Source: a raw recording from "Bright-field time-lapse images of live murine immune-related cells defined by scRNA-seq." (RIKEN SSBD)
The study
The depositors filmed single live mouse cells without labels, then isolated each with an automated cell picker and assigned its type by single-cell RNA sequencing. One set covers three cell lines (T cell, leukemia, hematopoietic progenitor); the other, which includes this movie, covers primary peripheral blood mononuclear cells (CD4+ T, CD8+ T and B cells).

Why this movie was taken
It is one of many recordings in a collection pairing live-cell images with a sequencing-defined type; it was not chosen for any event. It shows one primary B cell; any other cell in view is of unknown type. No treatment, stimulus or control is recorded; medium, temperature and substrate are unknown. Single-panel greyscale transmitted light (Nikon Ti2-E, 20x), one focal plane; brightness is optical contrast and depends on focus, not a reporter. 30 frames, 1 min apart, 0 to 29 min, none dropped or averaged. The field is 32 x 32 µm, enlarged 4x (0.08 µm per pixel as shown; original 0.32 µm), with fixed contrast. The crop appears re-centred on the cell in each frame (inferred), so travel cannot be measured and surroundings may shift.

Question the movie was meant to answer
The record states none for this cell. For viewing: what are the cell's outline, size and internal texture, and do they change or stay the same over 29 min?

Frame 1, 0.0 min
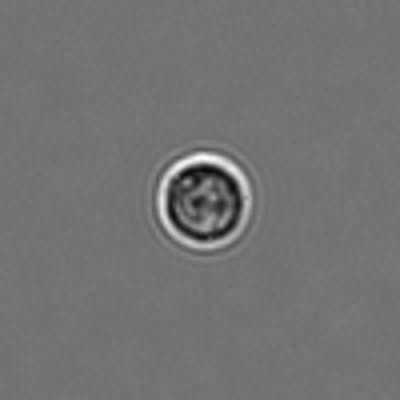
This primary mouse B cell is rounded, with no sign of polarity at this moment: its outline is nearly circular and bears no lamellipodium, uropod or bleb. It measures about 6 to 7.5 µm across, depending on where in the edge fringe the membrane lies, which fits a small, unactivated lymphocyte better than an enlarged blast.

In resting B cells generally, a nucleus packed with condensed chromatin fills most of the volume, leaving a thin shell of cytoplasm with a few mitochondria and vesicles. Cortical actin, tied to the membrane by ezrin-family proteins, probably helps hold the cell round, and in resting B cells this network restricts B-cell receptor diffusion (PMC5562439) until antigen or other signals loosen it. The mottled interior here is probably chromatin clumps overlaid by organelles, and the small refractile spot just under the membrane is perhaps a vesicle or mitochondrial cluster; without labels neither can be assigned, and focus affects both.

The continuous, smooth border suggests an intact membrane, though one frame cannot prove viability, and a round outline alone cannot show that the cortex is at rest. No stimulus is recorded and no neighbour touches the cell, so the recording tests whether an isolated B cell keeps its shape, volume and internal arrangement over half an hour or begins to remodel spontaneously.

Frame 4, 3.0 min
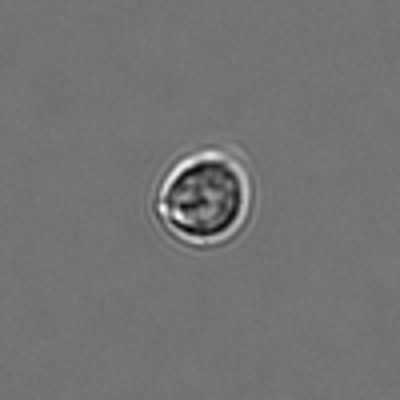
The B cell breaks its round symmetry within three minutes, so its cortex is active and its rounded state was temporary. The border is still nearly circular at 1 min, apart from a slight gap in the rim. By 2 min a small knob, roughly 1 to 1.5 µm across, protrudes within about 20 to 25 degrees of that gap, which may have marked the weak spot; by 3 min the knob is gone and the body tapers to a refractile point some 65 degrees further round. The cell may have rotated with its protrusion, or retracted one and formed another; one-minute sampling cannot separate these.

In lymphocytes generally, pressure from actomyosin contraction can push out blebs where the cortex weakens, and actin then reassembles and retracts them. Local actin polymerization or a tail-like contraction could also explain this shape. The taper may be early polarization, but the cell is not yet travelling: against the faint fixed background texture its body has shifted by less than 1 µm, which is within positioning error. The interior pattern shifts too, through rotation, organelle movement or focus. Overall size is roughly unchanged, with no gross swelling or fragmentation to suggest cell death.

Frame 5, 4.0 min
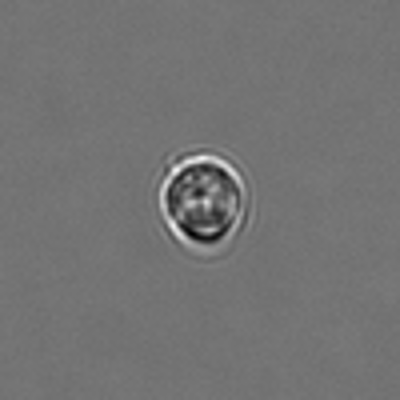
The B cell has exchanged its pointed taper for a broad, rounded cap, so the earlier asymmetry was not a fixed pole unless the whole cell turned. The refractile point is gone by 4 min, and the body is egg-shaped, bulging about a quarter turn around the perimeter from where it tapered. The cap is about 4 to 5 µm wide at its base, much broader than the knob at 2 min.

A bright arc separates the cap from the rounder, mottled interior, which is probably the nucleus with its surrounding organelles. Cytoplasm may therefore have collected at one side, in a broad bleb or in a part of the cell left behind as the body shifted; in migrating lymphocytes generally, such a cap can also be an early leading edge. The last reading gains no support here, because the body now lies about 1.5 µm from its starting place on the side away from the cap, a shift only slightly above positioning error. Rolling could instead bring an existing bulge into profile, and the softer rim there suggests it lies at a different focal height. The interior is rearranged too, which fits rolling. The border remains continuous, and the body is not larger.

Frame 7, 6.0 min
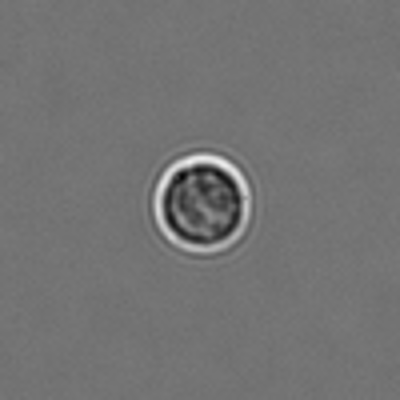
The B cell gives up its cap and rounds up again, so none of the shapes seen so far has become a lasting front or tail. The cap disappears between 4 and 5 min, leaving a slightly oval body with a small notch in its rim, and by 6 min the outline is nearly circular. As it rounds, the body shifts roughly 1.7 µm toward the side that bore the cap, close to its starting place. Cortical tension probably drew body and cap together as actin reassembled beneath the membrane; a rolling cell could instead have turned its bulge out of profile.

A rim irregularity at 4 min, the notch at 5 min and a dark spot just inside the edge at 6 min lie on about the same part of the perimeter, close to where the knob stood at 2 min. If they are one surface feature, the cell turned little, favouring retraction, but that link is tentative.

The cell is about 6.5 to 7.5 µm across, with no clear net volume change. Its thicker rim and softer interior may partly reflect a new focal height, so reorganization of chromatin or organelles cannot be inferred.

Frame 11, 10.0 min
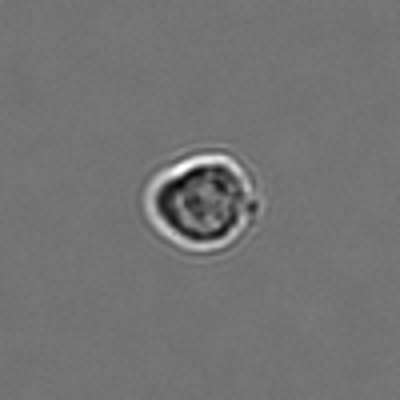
The B cell holds its round shape for about two minutes, then breaks symmetry again, so rounding is a pause between bouts of cortical activity. It stays nearly circular through 8 min. By 9 min the rim is thinner and uneven along one side, and by 10 min a knob about 1 µm across sits there, while the opposite side forms a broad, blunt bulge. The local rim change thus precedes the larger deformation.

This is the first frame with two distinct, opposed ends. The smooth bulge looks like a cytoplasm-filled front and the knob like a small tail, but the body has shifted the other way: it lies about 2.4 µm from where it sat while round, displaced toward the knob. The thin-rimmed, irregular side may therefore be the advancing or newly attached edge, with the bulge trailing. Alternatively, contraction may have squeezed out two unrelated blebs, or debris may be attached at the knob.

The dark submembrane spot keeps its place from 6 to 7 min, weakly favouring little rotation then, but it is not clear by 8 min. The body lengthens without clear swelling.

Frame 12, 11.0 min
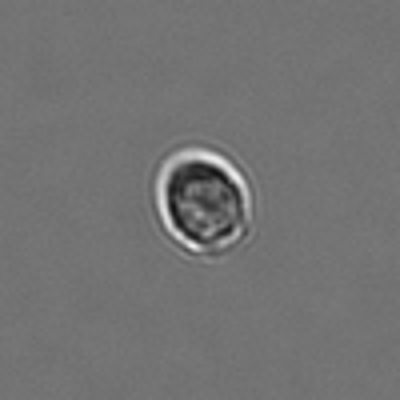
The B cell keeps its two-ended form for another minute while smoothing it into an oval, so this polarity outlasts a single frame. The broad end and the opposite rim defect both shift the same way around the perimeter, the broad end by roughly an eighth of a turn or more and the defect by somewhat less. That shared shift favours one polarity axis turning with the cell over two unrelated blebs, though new deformation at each end remains possible.

The knob has shrunk to a small dark spot at a weak stretch of rim, probably because the cortex pulled it in, or because it tilted out of profile. Its apparent movement with the cell makes loose debris less likely, but not attached debris.

A thicker dark zone fills the broad end, with the mottled interior nearer the opposite end. In migrating lymphocytes generally, cytoplasm collects ahead of the nucleus, but focus also alters this band, and the body still lies over 1 µm from its rounded position on the side away from the broad end. That gives no support to the broad end as a leading edge. The cell shows no clear swelling.

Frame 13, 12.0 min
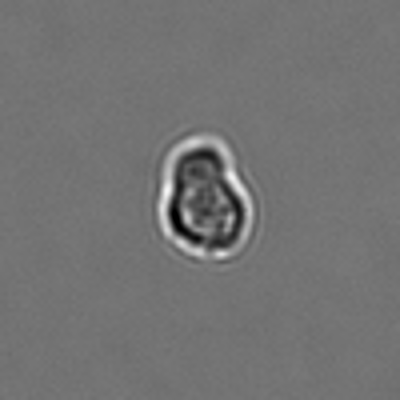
The B cell stretches into two unequal lobes joined by a shallow waist, its strongest polarization so far. The smaller, smooth lobe, about 3.5 to 5 µm wide, forms within a minute where the thick dark zone lay at 11 min. It does not advance: against the fixed background texture the body moves about 3.6 µm the other way, toward the irregular end, while the tip of the lobe stays behind or draws back slightly. The body lengthens by roughly 1.5 µm without narrowing and its projected area grows by about a fifth, so it probably thinned in depth or untilted.

The lobe looks smoother, apart from one small dark spot, while the coarser mottling, probably nuclear, stays in the larger part and tapers toward the waist. The lobe is therefore better read as a cytoplasm-rich trailing part, perhaps still anchored near the cell's resting place, than as a front. Traction or protrusion at the irregular end could have pulled the body away, and cortical contraction may shape the waist; neither can be seen directly. A large bleb on a displaced cell also fits. The unequal lobes give no evidence of division.

A gap in the opposite rim lies close to its previous position, making rotation alone an unlikely cause, though tilting remains possible. The former knob site is now smooth, so that feature was no lasting tail.

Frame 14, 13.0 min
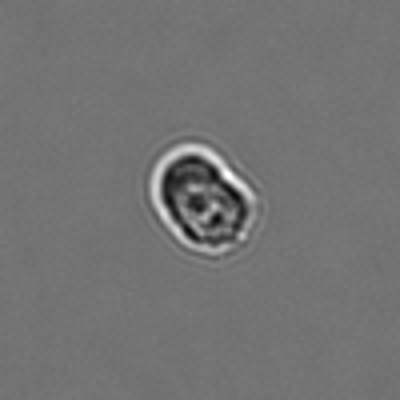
The B cell keeps its long axis but loosens its waist, so the lobe merges back into the body. One flank has smoothed out and the other keeps a shallow indentation. The lobe widens by roughly 1 µm while the cell shortens by about 0.7 µm, suggesting that the neck relaxed and cytoplasm or the deformable nucleus moved into it. A reversible waist fits a contractile ring of cortex or a subsiding large bleb; tilt could also hide one side of the neck. The body has not yet returned: it stays nearly 5 µm from where it sat while round.

The axis turns by about 20 to 30 degrees, but the surviving indentation stays near its former position, so rigid rotation alone does not explain the change. The narrower-rimmed opposite end becomes scalloped and bears a tiny refractile point. This end is the one toward which the body has shifted, so it may be a ruffled, attached edge rather than a contracting rear, or it may carry an attached particle. It has now been irregular since 10 min, though its features keep changing. Two dark spots stand out in the mottled interior; organelles, chromatin or a focus shift could produce them.

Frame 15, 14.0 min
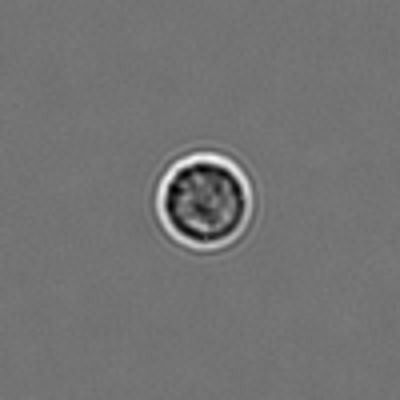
The B cell abandons its two-ended shape and springs back to a round form within a minute, ending the polarized bout seen from 10 to 13 min. The lobe, waist indentation and refractile point are all gone, and the outline is nearly circular apart from a faint kink in the rim. The body also recoils about 5 µm, toward the side where the smooth lobe lay, and ends within about 0.5 µm of its starting place. The loosening at 13 min therefore probably began a collapse rather than a nuclear passage into a stable front, and the return to one spot suggests the cell remained anchored there.

The long axis shortens by about 1.5 µm while the short axis widens by about 0.5 µm. Those opposite changes fit roughly constant volume and favour genuine rounding over an end-on view, which should show only the former width; partial tilting could still contribute. Loss of grip at the irregular end may have let cortical tension and the anchored side pull the body home.

The two dark spots are no longer distinct and the mottling is rearranged, through internal movement, rotation or focus. The continuous rim gives no sign of rupture, and this second return to roundness shows that deformation remains reversible.

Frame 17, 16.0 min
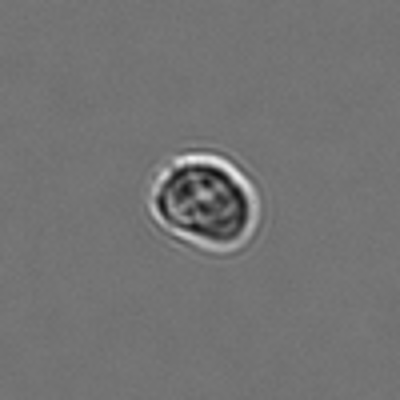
The B cell pauses in its round form for about a minute, then polarizes a third time, so the collapse at 14 min did not end its cortical activity. It is still circular at 15 min. By 16 min it has a broad, blunt bulge, a flattened flank beside it and a gap in the rim roughly opposite. Its long axis has grown by about 1 to 1.5 µm while the short axis has narrowed slightly, again fitting redistribution of contents at roughly constant volume.

A broad end opposed by an irregular rim repeats the arrangement first seen at 10 min. Recurrence favours coordinated polarity, probably a weakened or actin-rich cortex yielding while contraction acts elsewhere, over random blebbing, though neither is excluded.

At 15 min, refractile patches and a curved band gather on the side that bulges next. Organelles or cytoplasm may have shifted there before the outline changed, but rotation or focus could produce this match. Fine curved bands fill the bulge, with coarser mottling, probably nuclear, behind them.

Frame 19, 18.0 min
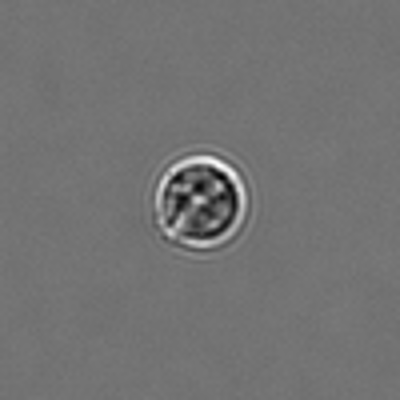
The B cell polarizes more clearly at 17 min, then rounds up by 18 min, so its third polarized bout lasts only about two minutes. At 17 min its two ends differ more than at 16 min, though it is no longer: a broad, smooth end lies opposite a narrowed end with a broken rim, a dark spot and refractile grains just inside. That arrangement fits a contracted rear gathering organelles or folded membrane, but a ruffled edge gripping the substrate would look similar, and the body lies just under 1 µm toward this end, too little to decide. Attached debris remains possible.

From 16 to 17 min, both ends turn the same way by roughly 30 to 45 degrees. At 18 min a rim defect lies further round in that direction, which suggests a persistent surface feature on a turning cell. A fainter notch remains near the 16 min site, so defects may also form anew.

The long axis shortens by about 1 µm with little widening, unlike at 14 min. The cell probably thickened in depth or tilted end-on, so true retraction is less certain here. A bright streak runs inward from the defect, perhaps a membrane fold or the edge of the nucleus.

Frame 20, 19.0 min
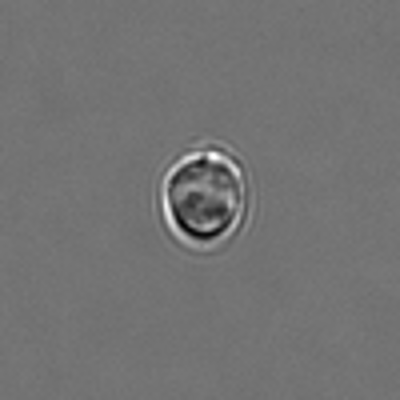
The B cell elongates again within a minute, so its rounding at 18 min was brief. It is now an oval about 8 by 6.5 µm, roughly 0.4 µm longer and 0.7 µm narrower than before, a modest change that fits cortical squeezing and redistribution of contents without swelling. If the cell was tilted end-on at 18 min, the third bout may never have stopped; otherwise this begins a fourth.

A rim gap with a dark spot and a refractile patch lies opposite an end lined by a thick dark crescent, renewing the earlier arrangement of an irregular end facing a smooth one. The crescent may be cytoplasm beside the nucleus, though focus also shapes it.

The 18 min defect and its inward streak are gone. The new gap is about 135 degrees away but only some 45 degrees from the fainter notch, so the cell either turned or remodelled a new site. This weakens the case for one persistent surface feature. The softer interior partly reflects focus.

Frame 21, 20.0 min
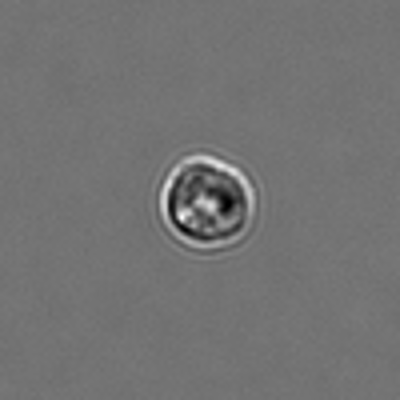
The B cell gives up its oval form and mostly rounds up within a minute, so the elongation at 19 min did not develop into another sustained bout. Its long axis shortens by about 0.4 µm while the short axis widens by roughly 0.8 µm. As at 14 min, this fits contents flowing back as cortical tension evens out, with no need for a volume change, although turning or tilting could contribute.

The rim closes where the gap, dark spot and refractile patch lay, but a flattened, slightly indented flank appears beside that site. The cortex may still be contracting there, or the surface fold may have smoothed incompletely.

The interior is now sharply mottled, with a dark patch on one side and refractile grains beneath the opposite membrane, far around the perimeter from the former gap. Grains therefore do not reliably mark a rear. They may be vesicles or mitochondria, but rotation and a new focal height prevent tracing them from 19 min.

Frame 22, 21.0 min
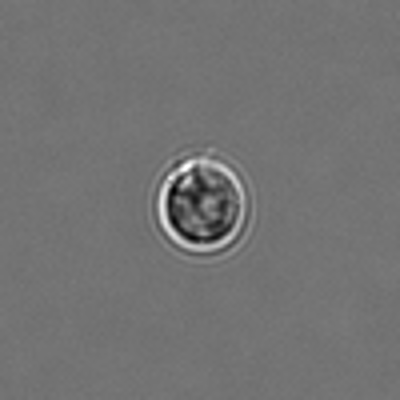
The B cell smooths one indented flank and flattens another, so its cortex keeps remodelling locally while the cell stays close to round. The flank indented at 20 min is now evenly curved, and a short flattened stretch with two refractile points lies roughly 50 to 60 degrees around the perimeter. A refractile patch sits just beneath it, with a dark cleft running inward alongside. Local contraction could be wrinkling the membrane and drawing organelles close.

If the flattening and grains are the same features as at 20 min, they have shifted in opposite directions, which rigid in-plane rotation cannot explain; remodelling at new sites or out-of-plane rolling could.

A faint speck just outside the rim near this site may be a fine protrusion, a released vesicle or attached debris. The cell is only about 0.3 to 0.6 µm narrower, a change that slight thickening, tilting or a new focal height could produce, so volume loss cannot be inferred. No distinct front has formed.

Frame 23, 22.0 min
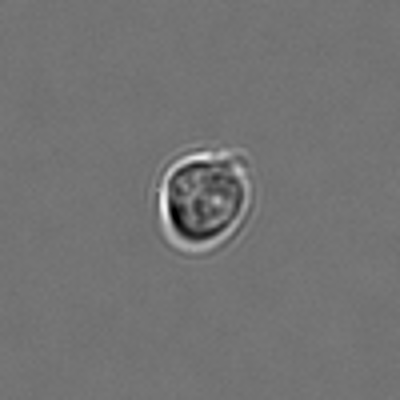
The B cell polarizes again within a minute, so the wrinkled flank at 21 min was not the end of its shape cycling. A broad, smooth end lined by a thick dark crescent now faces an end where the rim is broken and a faint knob, about 1 to 1.5 µm wide, projects between two refractile shoulders. The long axis grows by roughly 1 µm, including the knob, with little change in width, so the cell probably thinned in depth or untilted rather than swelled. The body also shifts by about 1.6 µm toward the knob, a little above positioning error.

The crescent already lined the same side at 21 min, while the flattened stretch has rounded out. The knob lies some 75 degrees from that flattening but only about 30 degrees from the outside speck, which may have been its beginning. It could be a small bleb where membrane left the cortex, or a thin protrusion on the side toward which the cell is moving; a tail fits less well with that shift, and attached debris is less likely given the interrupted rim. The refractile patch has gone from beneath the old site, through organelle movement, rolling or focus.

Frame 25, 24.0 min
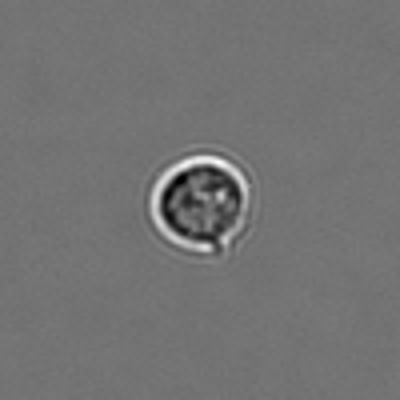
The B cell withdraws its knob and rounds up by 23 min, then opens a new local protrusion within the next minute, so cortical activity continues without a lasting pole. At 23 min the rim is continuous and nearly circular, and the long axis is roughly 0.6 to 1 µm shorter with slight widening. Retraction of the knob explains much of that loss, though thickening or tilting may contribute.

By 24 min a narrow, dark projection about 1 µm wide breaks the rim beside a refractile shoulder, some 120 degrees from the old knob. It joins the dark peripheral zone inside, suggesting that cytoplasm or folded membrane extends through a local cortical weak point; a bleb or short process fits better than loose debris. An interior refractile spot lies near its 22 min position. If it is the same organelle, a new site is likelier than rotation, but it is indistinct at 23 min. The body remains round, so this local change has not yet become whole-cell polarity.

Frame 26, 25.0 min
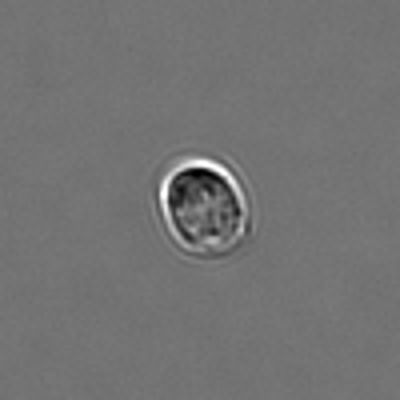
The B cell withdraws its narrow projection and elongates into a smooth oval within a minute, so the local breach at 24 min was followed by whole-cell polarity. The long axis stays near 8 µm while the short axis narrows by about 0.8 to 1 µm, so the cell probably thickened or tilted; real volume loss cannot be inferred.

A thick dark crescent again lines the broad end, opposite a weak, notched stretch of rim with a refractile patch beneath it. This notch lies only about 15 to 20 degrees from the former projection, so the patch may be membrane or organelles drawn inward as the cortex closed over a bleb or retracted a process. The body meanwhile shifts about 1.5 µm toward the notched side, a move just above positioning error that continues the drift from 23 min. The site of the projection may thus be where the cell protrudes or grips, rather than a rear being pulled in.

A small dark speck sits just outside the rim about 40 degrees the other way. It could be a new protrusion, a displaced remnant or attached debris. The interior refractile spot used earlier as a landmark is no longer distinct, so organelle movement, rolling and focus cannot be separated.

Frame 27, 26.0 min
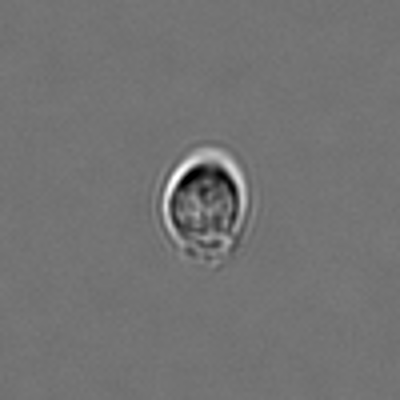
The B cell builds on the polarity it showed at 25 min, turning one end into its most elaborate form so far. The body lengthens by about 1 to 1.5 µm to roughly 9.5 µm at nearly unchanged width, so it probably thinned in depth or untilted rather than swelled. The smooth end narrows into a dome lined by the dark crescent, while the opposite end, where the notch and refractile patch lay, becomes a granular cap about 1.5 to 2 µm long, without a continuous rim.

A bright band separates this cap from the mottled, probably nuclear, body. The cap resembles a uropod, where myosin contraction gathers folded membrane and organelles at the rear of migrating lymphocytes. It also resembles a thin, ruffled leading edge: the body still lies about 2 µm from its rounded position on the cap's side, and a crawling T cell in the same collection leads with a similar granular, rimless end. That makes a transient front the better guess, though clustered small blebs would fit too. Both ends keep their sides, favouring growth at an existing pole. The outside speck is no longer distinct; it may have merged with the cap. The broader, softer rim of the dome could reflect tilt or a focus change.

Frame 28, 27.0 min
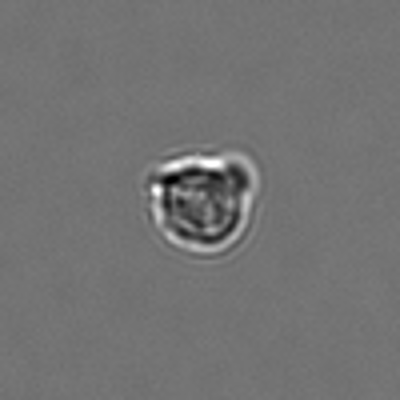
The B cell dismantles its granular cap within a minute and deforms elsewhere, so the pole strengthened at 26 min was not stable. A smooth, continuous rim closes the former cap site, while the opposite dome flattens between a rounded lobe, about 2.5 to 3 µm wide, and a corner bearing a refractile point. The cell shortens along its old axis by roughly 1.5 to 2 µm and widens by about 2 µm. Its projected area grows by some 10 to 20 percent, so it probably flattened or untilted as contents were redistributed; swelling cannot be strictly excluded in one focal plane.

The lobe's smooth, thin rim and dark contents continuous with the body suggest a cytoplasm-filled bleb pushed through weakened cortex, perhaps as contraction flattened the neighbouring side; an actin-driven protrusion also fits. The body shifts about 2 µm toward the corner and away from the lobe, so the lobe may also be a part left behind. The lobe and corner lie only some 120 degrees apart, so simple in-plane rotation of the old two-ended form cannot explain this shape, though rolling may contribute. Such rapid loss favours a transient protrusion or clustered blebs over an established uropod.

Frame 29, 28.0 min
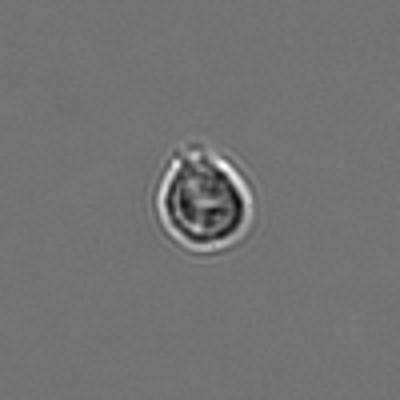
The B cell withdraws both its lobe and its refractile corner within a minute and becomes a teardrop, returning to a two-ended form. The rim now breaks over about 2 to 3 µm between two refractile shoulders, with a bright spot in the gap and fine granules just inside. This end lies about midway between the lost lobe and corner, where the flank was flat at 27 min. Contraction of that flank may have gathered folded membrane and organelles; small blebs pushed through a weakened cortex, or a new ruffled edge, would also fit. The body moves nearly 3 µm, broadly toward the side of this breach.

The smooth, broad end now occupies the side that carried the granular cap at 26 min, so the polarity has roughly reversed. Either the poles were rebuilt, or the cell rolled between frames; the body's movement, also opposite to its shift at 25 and 26 min, favours rebuilt poles. The body is over 1 µm narrower and up to 1 µm shorter, and its projected area falls by about 15 percent, so thickening or tilting is likelier than volume loss. A bright bar crosses the mottled, probably nuclear, interior, but rolling or focus could expose it.

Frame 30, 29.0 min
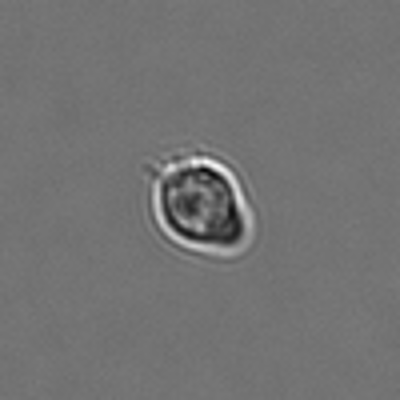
The B cell ends the recording with a new lobe while its 28 min breach largely closes, so its polarity is being rebuilt again. The rounded lobe, about 3 to 3.5 µm wide, has a smooth rim, dark contents continuous with the body and one concave flank. This fits cytoplasm moving into a bleb or an actin-driven bulge beside the mottled, probably nuclear, body. The cell lengthens by roughly 1 to 1.5 µm with little change in width, so it probably thinned in depth or untilted.

The opposite end has a beaded rim, a small notch and a faint projection about 1 µm long, perhaps a retraction fibre, a fine protrusion or folded membrane. Both ends shift the same way by roughly 40 to 45 degrees, but a bright inner arc and patch move less, which weakly favours remodelling over in-plane rotation.

Over 29 min, the cell changed shape repeatedly without evident rupture or net growth, and no pole lasted more than a few minutes. It also went nowhere: the body made short excursions of about 1 to 5 µm, in each case away from the smoother end, and finishes little more than 1 µm from where it began. Its cortex is therefore active without sustained migration, while its small size still fits an unactivated lymphocyte.

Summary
This primary B cell behaves as a small lymphocyte with a restless cortex and no sustained migration. In lymphocytes generally, actomyosin tension rounds the cell, while local cortical weakening or actin assembly lets cytoplasm push outward around a large, deformable nucleus. Here the cell starts round (0 min), forms a knob, a taper and a cap (2 to 4 min), and rounds up by 6 min. It then polarizes from 10 to 13 min, with a lobe and waist at 12 min, and at 14 min collapses to round while its body recoils about 5 µm to its starting place. Shorter bouts follow at 16 to 17, 19 and 22 min, separated by rounder states. A narrow projection at 24 min precedes elongation at 25 min and a granular, rimless cap at 26 min. The cell dismantles that cap at 27 min, becomes a teardrop at 28 min and ends with a new lobe at 29 min. Measured against the faint fixed background texture, it makes excursions of about 1 to 5 µm and finishes little more than 1 µm from its start. Blebbing, actin-driven protrusion and rolling cannot be fully separated.

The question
The movie answers this largely for outline and size, less for the interior. The outline clearly changes, from nearly circular (0, 6, 14 and 18 min) to oval, lobed or teardrop-shaped (11, 12, 26, 28 and 29 min). Overall size stays similar: the cell is about 6 to 7.5 µm across when round and roughly 9 to 10 µm at its longest (12 and 26 min), with no progressive growth. Projected area rises by up to about a fifth in some elongated or spread frames (12 and 27 min) and falls back, so the cell probably changes depth or tilt; constant volume is plausible but unproven in one focal plane. The interior stays mottled throughout while its pattern changes repeatedly, with a refractile streak at 18 min and a refractile spot at 24 min. Rolling and focus prevent assigning those changes to the nucleus or organelles.

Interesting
First, the cell repeatedly breaks symmetry and rounds up, perhaps more often after 15 min. The cortex may be excitable without a sustained cue, or the cell may be responding to handling, temperature or an unrecorded signal. Such activity is not shared by all cells: of three other B cells in the collection, one stayed nearly round for 29 min and two kept deforming while moving well over 100 µm. The cycling is fairly certain; the acceleration is weakly supported. Filming at controlled temperature, every few seconds, with and without myosin II or actin inhibitors would test this.

Second, a smooth end, often with a dark crescent, repeatedly faces a broken or beaded rim (11, 22, 25 and 29 min), and the body shifts away from the smooth end in all the clearly two-ended frames, then returns as the cell rounds. The smooth end is therefore unlikely to be a leading front; it may be a trailing or anchored part, with protrusion or grip at the irregular end. The direction is well supported, although many single shifts are close to positioning error; the mechanism is a guess. Labelling F-actin, myosin, ezrin-family proteins, adhesions and the nucleus would test it.

Third, the granular cap of 26 min gives way to a smooth end on the same side by 28 min, and the body's shift reverses too. The cap looks like a uropod, but a crawling T cell in the same collection leads with a similar rimless end, so it may be a short-lived front. Polarity probably reverses by rebuilding its poles, but rolling remains an alternative. Fast three-dimensional imaging with a surface landmark would distinguish them.

